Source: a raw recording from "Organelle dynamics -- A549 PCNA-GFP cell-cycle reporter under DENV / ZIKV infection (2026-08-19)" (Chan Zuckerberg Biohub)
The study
Live A549 human lung adenocarcinoma cells, endogenously tagged with PCNA-GFP and seeded at 70,000 per well, are left uninfected or infected with Dengue or Zika virus at MOI 5 and imaged in 3D on the mantis correlative label-free and light-sheet microscope.

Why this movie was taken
It is one of 25 fields of the uninfected control (well B2), filmed for comparison with the Dengue (B3) and Zika (B4) wells; it was not chosen for what it shows. Left panel: PCNA-GFP (white), which reports DNA replication foci, an S-phase marker. Right panel: label-free phase of the same field, one plane. 67 frames, 30 min apart, from 5 to 38 h after the other wells were infected; no virus was added here. 0.227 µm per pixel. Fluorescence is a projection that may not span the whole cell depth, reduced in size, at gamma 0.55 with fixed contrast; the brightest parts can saturate. Bleaching, drift and focus are uncorrected. Virtual-stain channels and nuclear tracks are not shown. Fields of one well may overlap, so they are not independent replicates.

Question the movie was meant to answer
How do the PCNA signal and the appearance of uninfected cells behave over this period, as a baseline for the infected wells?

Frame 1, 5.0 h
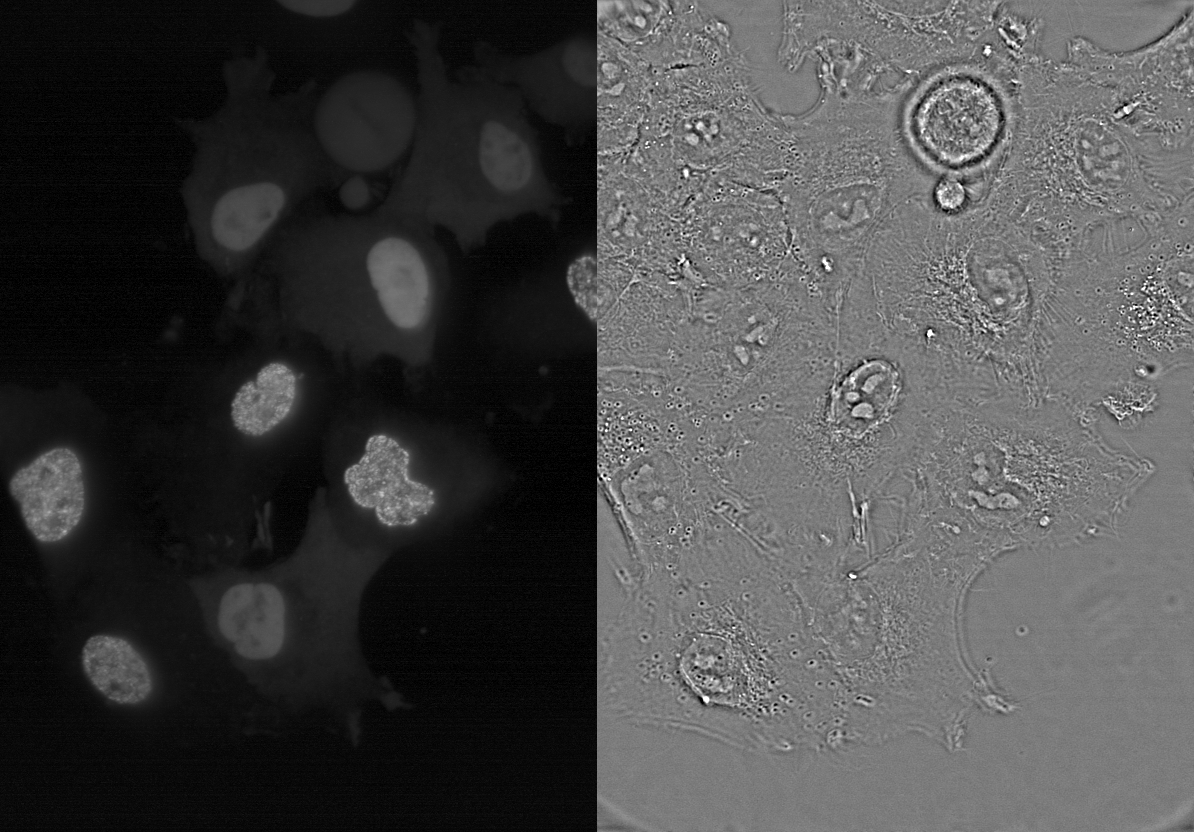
These are A549 lung adenocarcinoma cells, spread in a patchy sheet with open substrate beside it, and they divide without any virus added. PCNA is the sliding clamp that holds DNA polymerase on its template. In other cells it is diffuse in the nucleus during G1 and G2, gathers into replication foci in S phase, and spreads through the cell once the nuclear envelope breaks down. This control asks how that cycle and cell appearance run over 33 h, so that effects of Dengue or Zika can be told apart from ordinary growth, crowding or imaging stress.

The population is asynchronous. Five nuclei, one cut by the field edge, carry fine PCNA puncta, so they are replicating; one is deeply lobed yet still studded with foci. Several others hold smooth PCNA with a faint cytoplasmic pool, fitting G1 or G2, which one frame cannot separate. A rounded cell has PCNA throughout, crossed by a darker band, probably the chromosome plate of a metaphase cell; the small round body beside it is unexplained.

Phase shows dense nucleoli and perinuclear granules in flattened cells. Several nuclei in the upper left have almost no PCNA signal, perhaps because those cells are untagged or have left the cycle, so PCNA does not report on every cell.

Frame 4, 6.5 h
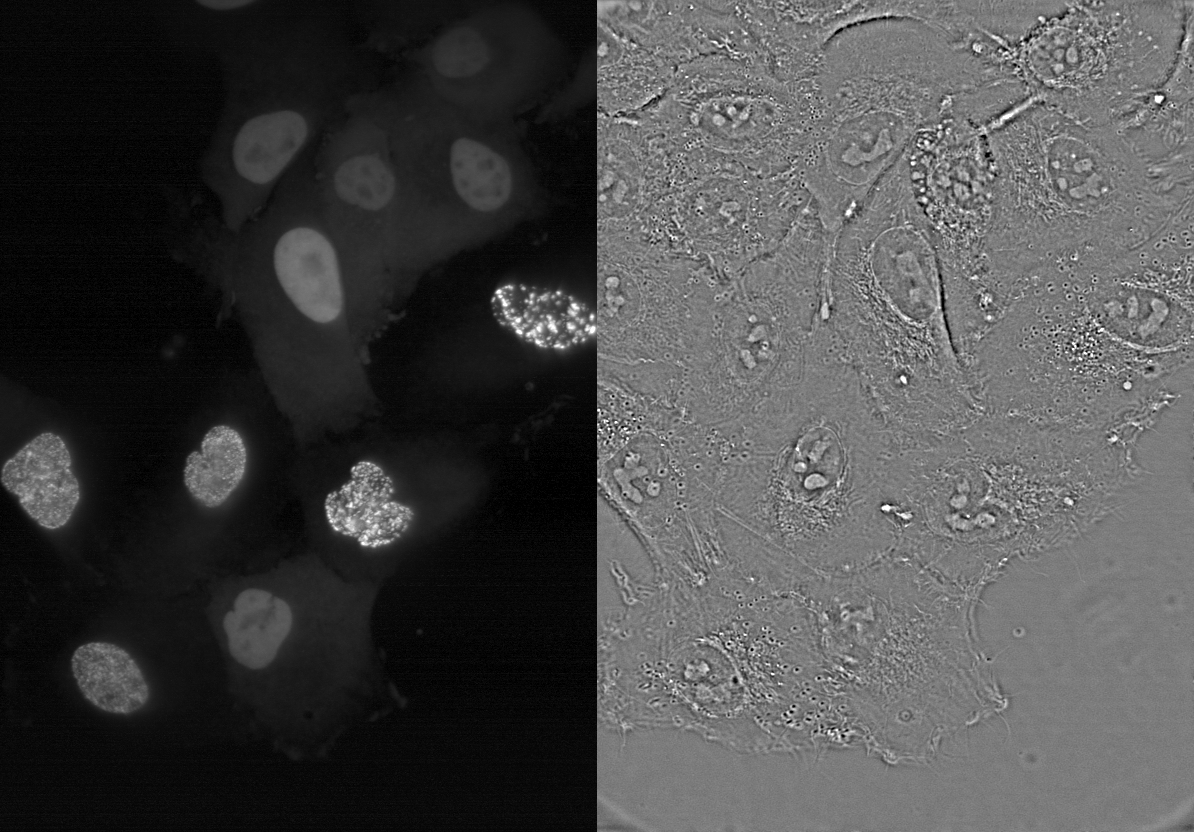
The rounded cell was indeed in metaphase: it has divided, and both daughters are now entering G1. Two bodies already stand apart at 5.5 h, so anaphase and furrowing fit within about 30 minutes. By 6.0 h each daughter has a dim PCNA nucleus, as expected once the envelope reseals and imports PCNA; by 6.5 h nucleolus-like dark areas mark the lower one. Both flatten, with knobbly surfaces that probably hold spare membrane for spreading, but a thick intercellular bridge still links them as they pull apart, so abscission looks unfinished. The small round body is lost from view, its fate unseen.

Replication advances at different stages. In the nucleus at the field edge, fine PCNA puncta have become fewer, larger, brighter foci, a pattern that in other cells accompanies the move from early to mid or late S phase, when clustered heterochromatin is copied. The lobed nucleus coarsens more modestly, while the other three keep fine foci and are probably earlier in S.

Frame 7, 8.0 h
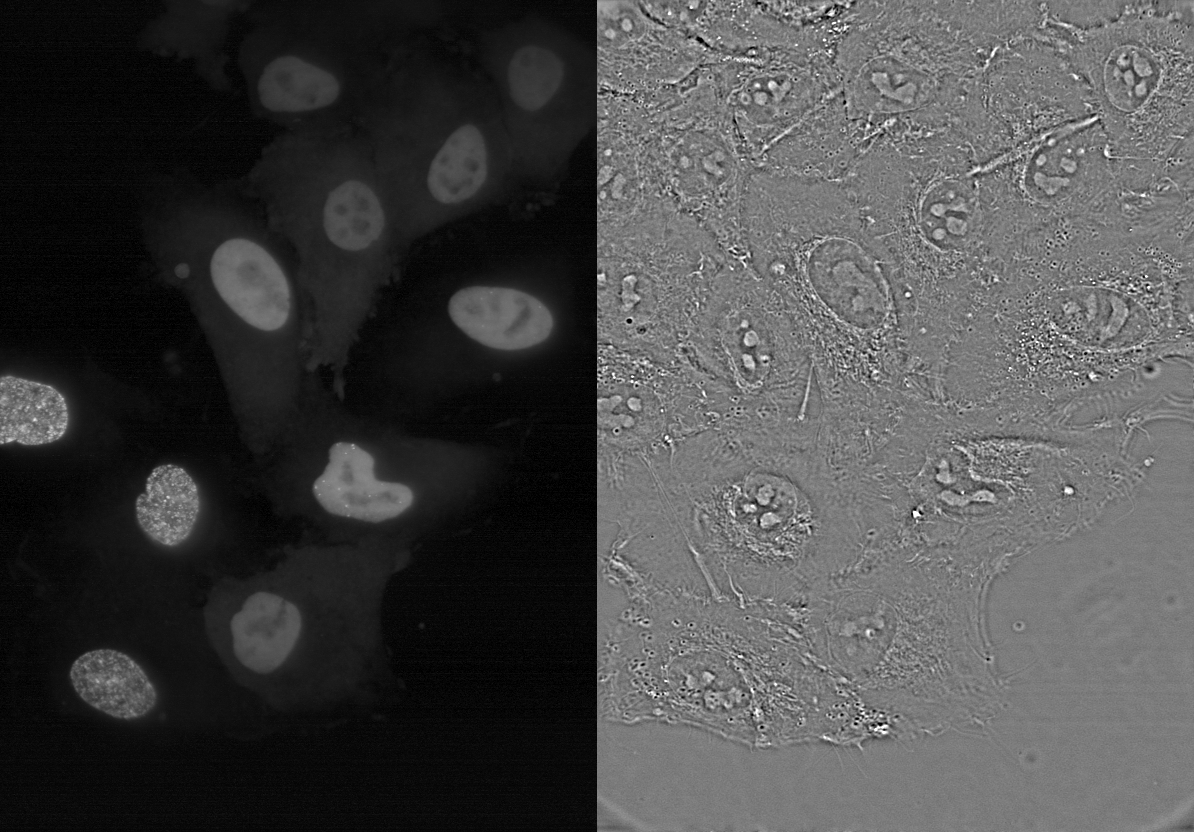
Two cells have finished copying their DNA and entered G2. In the nucleus at the field edge, coarse PCNA foci give way by 7.0 h to diffuse signal with a few residual puncta, and by 8.0 h it is almost smooth. The lobed nucleus follows: its foci become fewer and larger by 7.5 h, then nearly vanish by 8.0 h. The coarse pattern seen at 6.5 h was therefore late S. Clamps are probably unloaded as the last clustered replicons finish, releasing PCNA into the nucleoplasm, and the leftover puncta probably mark the final sites. The other three replicating nuclei keep many fine foci, so they are earlier in S.

The daughters have lost their knobbly surfaces and spread, and their PCNA-containing nuclei now show clear nucleoli, consistent with early G1. A straight bridge, longer than before, still seems to join them, so cell separation lags well behind nuclear reassembly.

A small PCNA-positive body appears beside one large smooth nucleus at 7.0 h and persists; it could be a micronucleus or a cell fragment.

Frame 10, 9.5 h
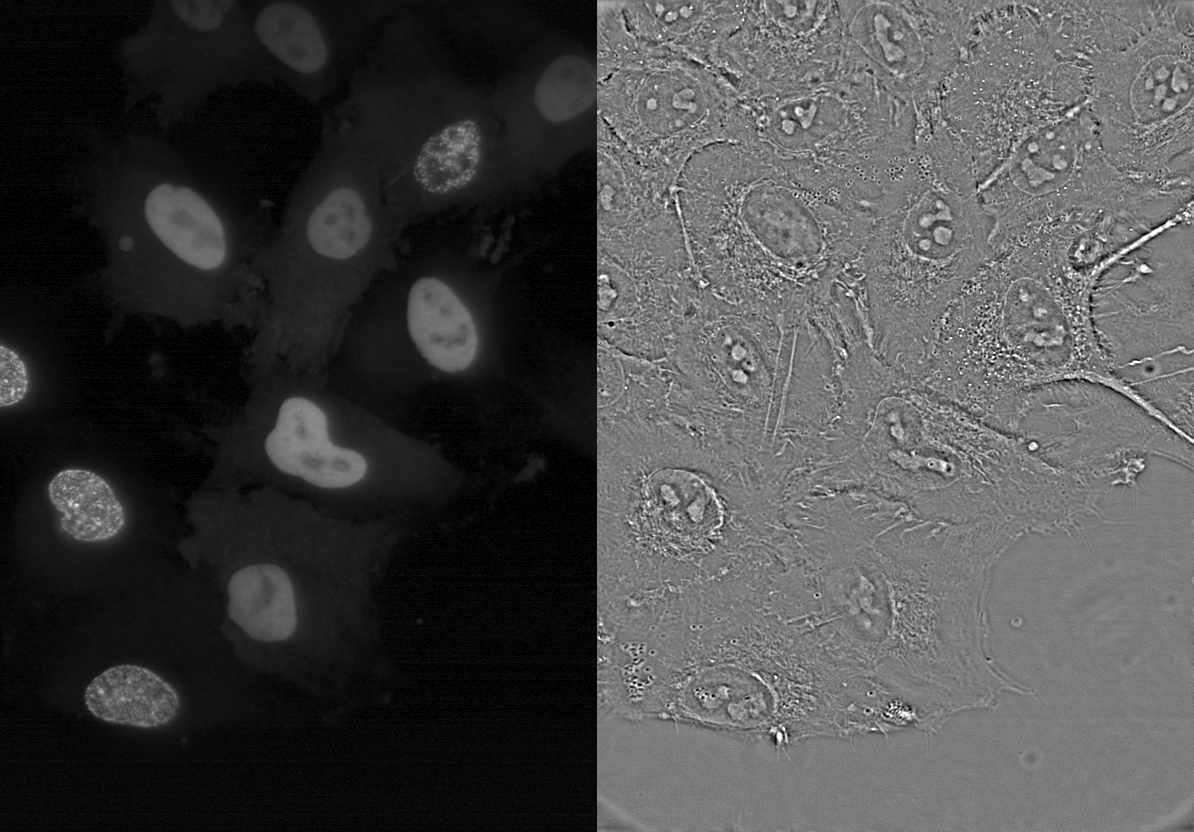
A new cell enters S phase. The nucleus lying beside the daughters' bridge holds smooth PCNA at 8.0 h and nearly so at 8.5 h, then is full of bright foci by 9.0 h. Its earlier smooth pattern was therefore G1. The abrupt change fits clamp loading at many licensed origins within about 30 minutes. The three cells already replicating keep their foci, coarsening slightly in the notched nucleus. The lobed nucleus loses almost all its last puncta, supporting G2 entry.

The other G2 cell stays in interphase, with PCNA still nuclear, but its nucleus turns as a gap opens alongside. Smooth concave edges and straight fibres there suggest actomyosin tension pulling cells apart while adhesions hold.

The bridge-like line persists between the probable daughters, about 4 h after anaphase, though it could now be a remnant. The small PCNA-positive body moves with its large nucleus, favouring a micronucleus over loose debris.

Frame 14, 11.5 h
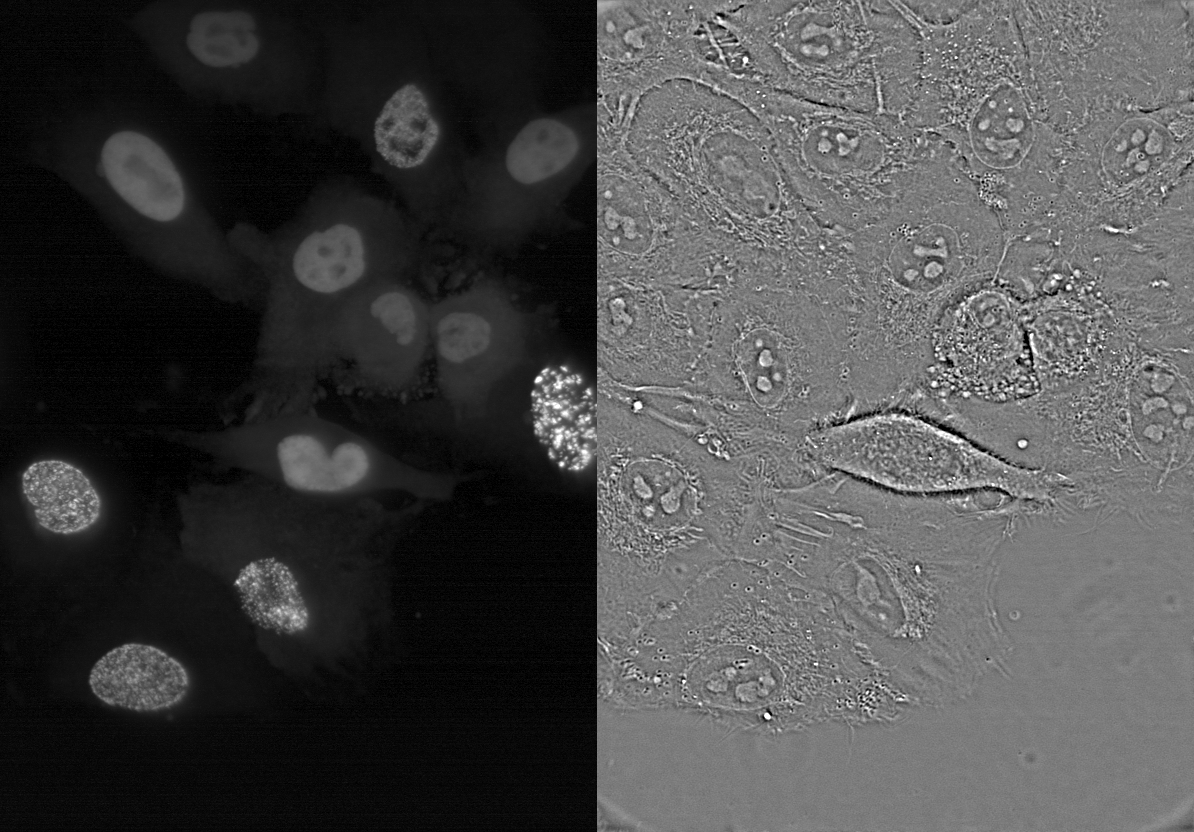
The G2 cell followed since 7 h divides. PCNA is still nuclear at 10.0 h; by 10.5 h the cell is round, with PCNA throughout except a thin dark line, a metaphase plate seen edge-on. At 11.0 h two daughters have separated and PCNA is re-entering their nuclei, clearly so by 11.5 h as they spread with knobbly surfaces. Envelope breakdown thus came about 2.5 to 3 h after its foci nearly vanished, confirming G2. Its taut processes disappeared as it rounded.

The lobed G2 cell looks next: at 11.5 h it contracts into a thick spindle shape and the nucleolar voids in its PCNA fade, while PCNA stays mostly nuclear. This suggests prophase, with nucleoli dissolving before the envelope opens.

The smooth nucleus near the free edge fills with foci between 11.0 and 11.5 h, so it was in G1 and has entered S. A cell arriving from outside the field carries foci that enlarge and brighten, consistent with progression toward late S.

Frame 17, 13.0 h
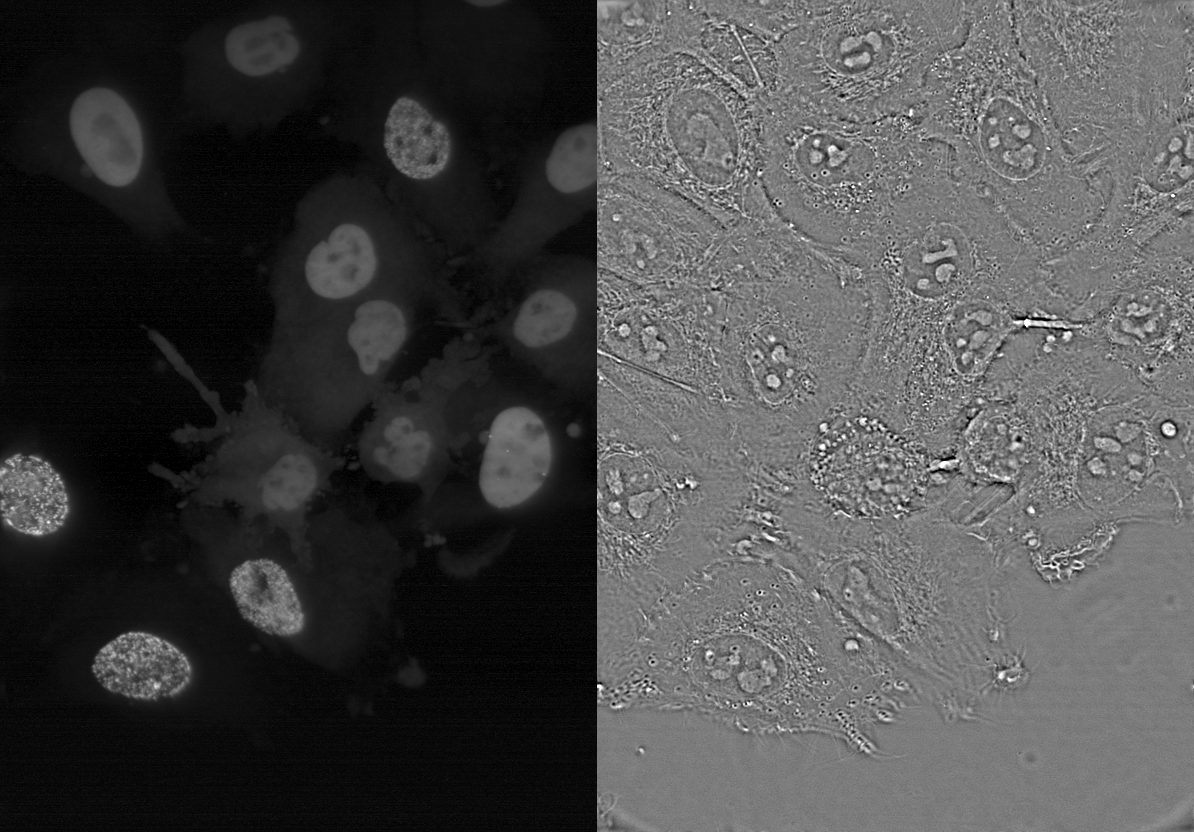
The lobed G2 cell divides, which supports the prophase reading. By 12.0 h it is a sphere filled evenly with PCNA, so the envelope opened within 30 minutes, about 4 h after its foci nearly vanished. Branched retraction fibres still tether it. By 12.5 h two blebbing daughters have separated, PCNA just beginning to concentrate inside. By 13.0 h both have PCNA-positive nuclei with nucleolar voids and are respreading, joined by a short bridge. One nucleus is strongly lobed, perhaps from uneven envelope reassembly.

The newly arrived cell finishes S phase: its dense, bright foci thin to scattered spots by 12.0 h and a few puncta by 12.5 h, while diffuse PCNA remains. This fits clamp unloading as the last clustered replicons finish, and entry into G2.

The earlier daughters' nuclei enlarge in G1, one keeping a bud, and a taut line, probably their bridge, spans the widening gap. The other four replicating nuclei keep their foci, so S phase outlasts mitosis by hours.

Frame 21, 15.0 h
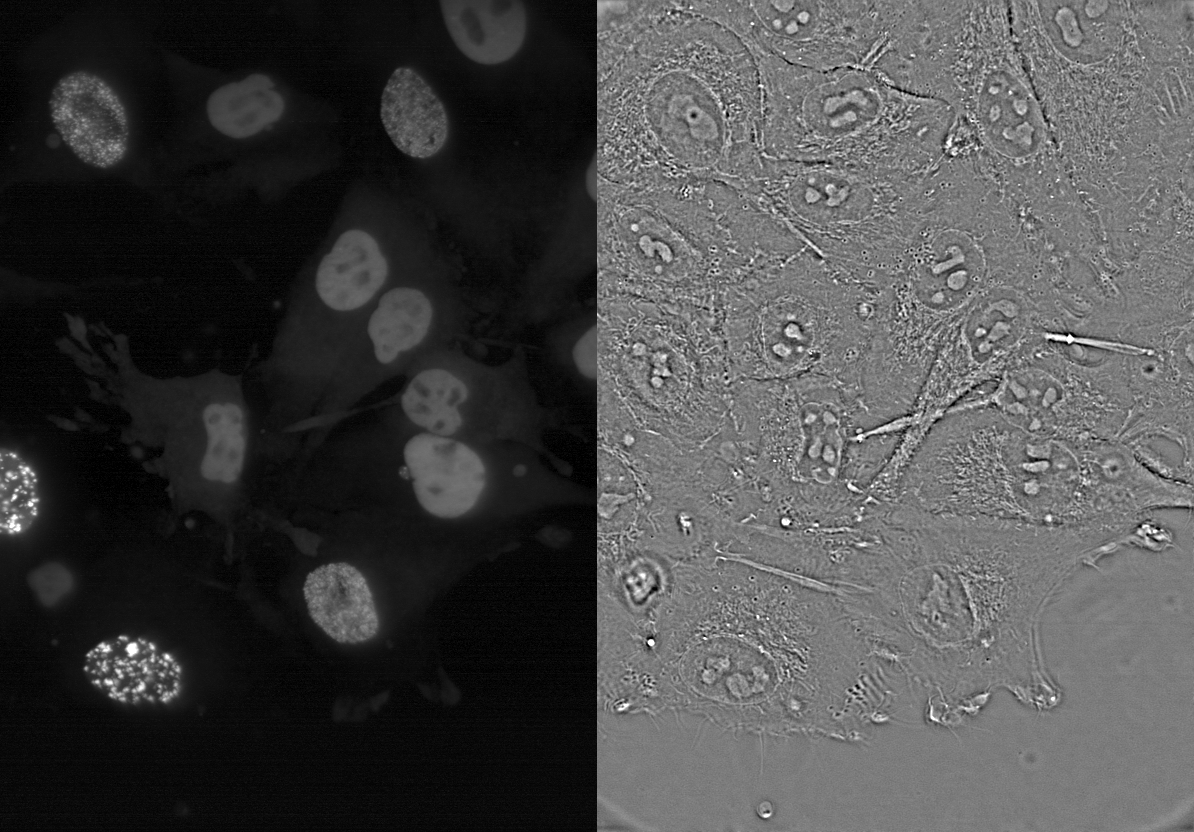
Two replicating cells move into late S while another begins copying its DNA. In the lower-left nucleus, dense fine PCNA puncta cluster by 14.0 h and become fewer, larger, very bright foci by 15.0 h; the nucleus at the left edge coarsens in the same way. Replication has probably shifted to clustered, late-firing heterochromatin. The large oval nucleus at upper left stays smooth through 14.5 h, then fills with foci by 15.0 h, so it was in G1 and loaded clamps within about 30 minutes. The replicating nucleus near the free edge keeps fine foci, fitting its recent S entry.

The newest daughters stop blebbing and spread as PCNA builds up in their nuclei. Both nuclei stay misshapen, one lobed and one waisted, so G1 growth has not yet smoothed them. A lengthening line between them is probably their bridge, so abscission again seems slow.

The recently arrived G2 cell loses its last puncta by 13.5 h. A small PCNA-positive bud at its nuclear edge becomes clearer, perhaps a micronucleus or nuclear bleb.

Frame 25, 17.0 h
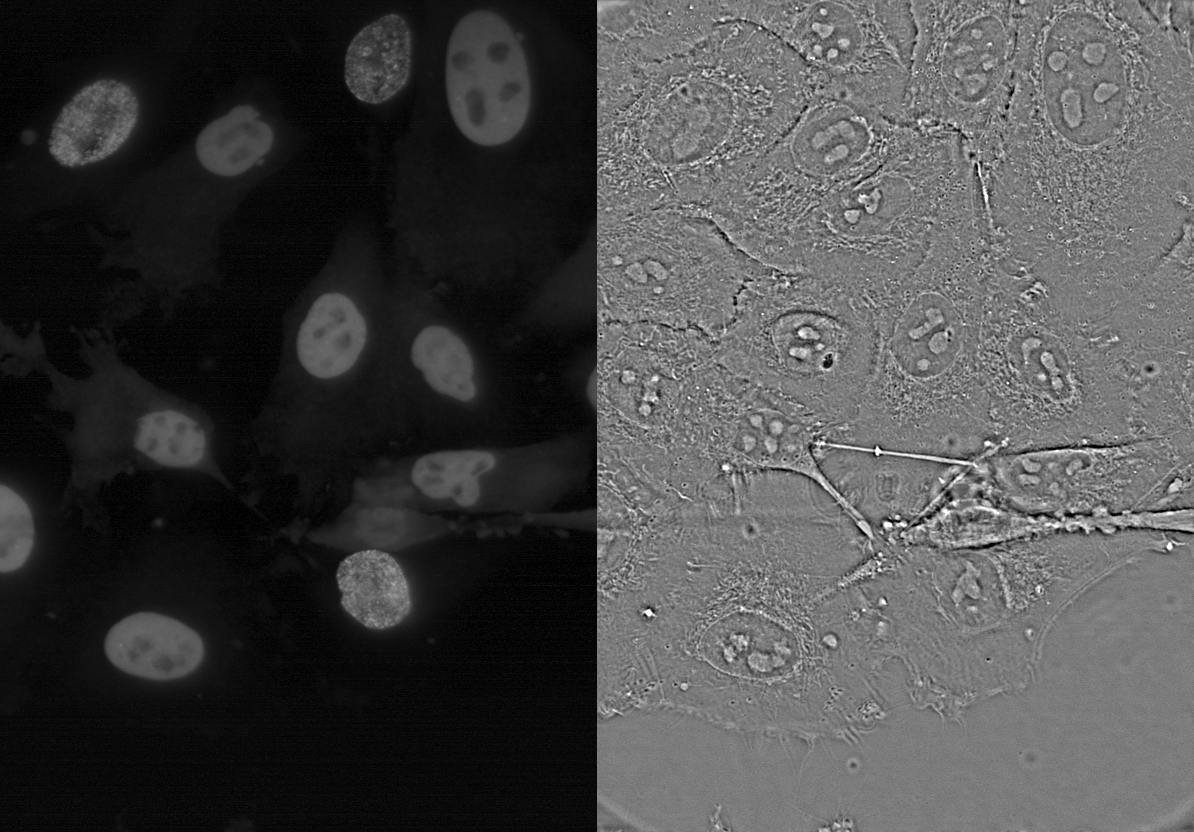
Two cells finish S phase and a G2 cell enters mitosis. In the lower-left and left-edge nuclei, the very bright foci of 15.0 h have almost all gone by 15.5 h; the lower-left one keeps a few puncta that fade by 17.0 h. Clamps are probably unloaded quickly as the last clustered replicons finish, so the coarse pattern was indeed late S.

The G2 cell that arrived earlier still holds PCNA in its nucleus at 15.5 h. By 16.0 h PCNA fills a contracting, spindle-shaped cell, and by 16.5 h the cell is a sphere, so its envelope opened before rounding was complete, about 2.5 h after its last puncta disappeared. At 17.0 h an irregular, dim body is respreading there, probably after division, though two daughters are not clearly resolved.

Of the latest sister nuclei, the waisted one becomes compact while the other stays lobed. A taut line with a central bead, probably a midbody, still spans them about 4.5 h after anaphase, supporting slow abscission. The other three replicating nuclei keep fine foci.

